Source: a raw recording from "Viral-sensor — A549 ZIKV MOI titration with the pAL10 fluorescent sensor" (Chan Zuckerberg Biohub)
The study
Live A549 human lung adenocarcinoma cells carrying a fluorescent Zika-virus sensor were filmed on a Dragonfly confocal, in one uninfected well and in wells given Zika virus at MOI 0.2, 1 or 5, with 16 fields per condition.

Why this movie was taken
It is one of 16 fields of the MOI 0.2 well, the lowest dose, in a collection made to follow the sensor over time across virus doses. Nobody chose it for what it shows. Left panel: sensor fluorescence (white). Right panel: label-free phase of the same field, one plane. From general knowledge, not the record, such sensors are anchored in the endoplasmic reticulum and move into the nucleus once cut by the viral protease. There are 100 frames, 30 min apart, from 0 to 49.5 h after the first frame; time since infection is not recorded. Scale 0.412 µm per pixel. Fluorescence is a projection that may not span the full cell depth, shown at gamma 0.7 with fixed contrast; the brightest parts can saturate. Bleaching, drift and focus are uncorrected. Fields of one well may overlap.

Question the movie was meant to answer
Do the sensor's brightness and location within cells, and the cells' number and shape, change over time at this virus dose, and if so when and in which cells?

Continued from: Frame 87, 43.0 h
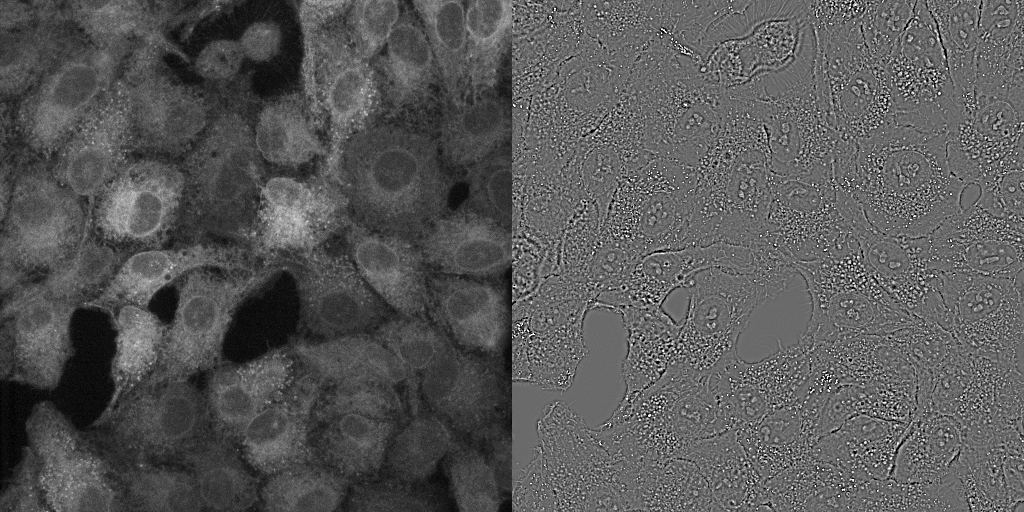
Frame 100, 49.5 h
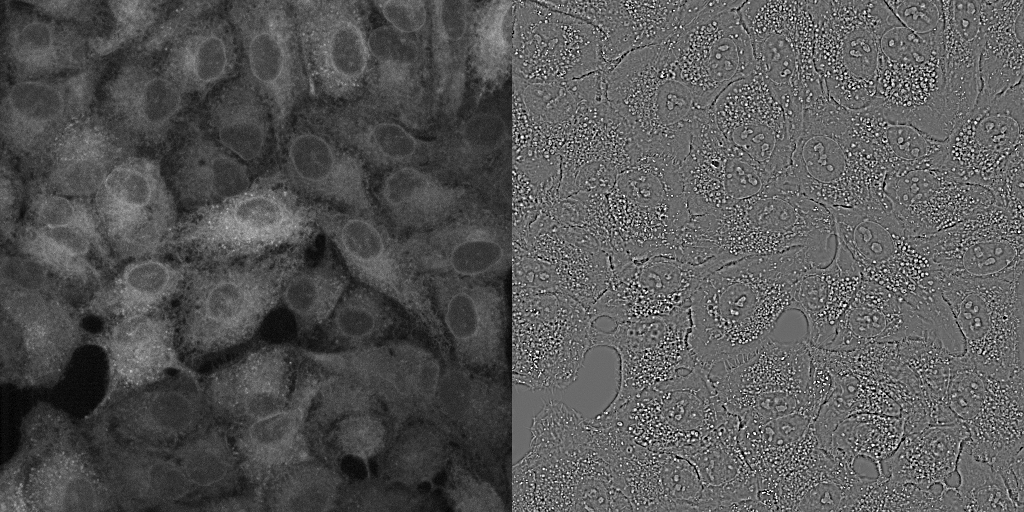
The cells are still proliferating at the end of the film, with no convincing sensor cleavage. At 44.5 h the broad cell right of centre holds a sharp sensor-free patch, probably its chromosomes, and is two bodies amid new gaps at 45 h. A dim central cell shows such a patch at 45 h and is two cells by 46 h, and a cell at the left edge rounds up at 45 h and is two by 45.5 h. A cell beside the large gap rounds into a ball by 47.5 h, reopening it, and is two spreading daughters by 48.5 h with darker nuclei. The pair near the top had re-spread by 44 h.

The compact bright cell's ER mass loosens and dims by 49.5 h as it flattens, while the central daughters also hold their ER to one side. Both favour contraction or crowding over Zika remodelling. The other bright cell sends out a process at 43.5 h and elongates, its nucleus still rimmed.

The field dims, but uninfected fields dim over these hours too, and nuclei stay about as dark relative to the ER as at 43 h. The sensor can report infection: in another field of this same well two nuclei are brightly filled by 45 h, and at MOI 5 many are. Protease is therefore undetected in these cells, probably because the low dose left them uninfected; weak or later infection is not excluded.

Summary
These A549 cells carry a sensor that labels the ER and the nuclear envelope continuous with it; cleavage by the Zika protease should send its fluorescent part into the nucleus. No convincing nuclear filling appeared, although filled nuclei are plain in another field of this well and in many cells at MOI 5. Instead the movie shows a growing epithelium. At 0 h the cells form separate islands covering about a third of the field. They crawl by ruffling lamellae and divide: clear mitoses begin at 7 h and recur through 10–23 h, a burst comes at 29–33 h, and more follow up to 48.5 h. The islands join from 25 h, and from 36 h they form a nearly continuous sheet over more than 90% of the field. Rounding for mitosis repeatedly reopens gaps, which re-spreading daughters and neighbours close again; smooth concave margins suggest actomyosin tension. During mitosis the sensor is excluded from probable chromosomes, then outlines the re-formed nuclei, as expected if it stays membrane-bound. Cells glow when compact and dim when they flatten, probably because their ER piles up and spreads out.

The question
The movie answers for this field. Location: nuclei that can be judged stay rimmed and darker than the ER throughout. Brief paling across many cells fits focus, and single indistinct nuclei regain their rims (28.5, 34, 38.5 and 43 h). By contrast, nuclei fill from about 12–14 h in an MOI 5 field, and in another field of this well one fills by 31.5 h and another by 43.5 h. Brightness: it changes with cell shape, as in the edge cell at 13–19 h. Fluorescence over the cells falls by about a quarter between 42 and 49.5 h, but two uninfected fields fall by 15–26%, so this loss need not be Zika; bleaching, flattening and dilution by division cannot be separated. Number and shape: cells increase through division and probably immigration, round up and re-spread, without obvious cell death. No change can be assigned to Zika. The well was infected but these cells probably escaped; without viral staining, weak or late infection is not excluded.

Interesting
1. Refractile granules roughly double between 28 and 49.5 h, mostly after 44 h. Uninfected fields show a similar late rise, so infection is not needed; lipid droplets or lysosomes may accumulate with crowding or ageing medium. I am moderately sure of the increase, as focus changes it from frame to frame, and unsure of the cause. Test with BODIPY and LysoTracker, with and without medium changes.

2. One ruffling edge cell has round sensor-free vacuoles from 17.5 h and again from 24.5 h, divides at 32–32.5 h, and a daughter has vacuoles again by 34 h. Ruffling may feed macropinosomes that are inherited or made anew. The vacuoles are clear; their origin is a guess. Test with fluorescent dextran uptake, a macropinocytosis inhibitor and Zika antigen staining.

3. Some cells mass their ER beside an indented nucleus, one from 34 h and others at 40–43 h; in the bright one it loosens by 49.5 h. It resembles the perinuclear ER that Zika gathers in other work [PMC10754076], but uninfected cells do the same, so contraction or crowding is likelier, with fairly high confidence. Test with dsRNA and NS3 staining after imaging, and by relaxing myosin.

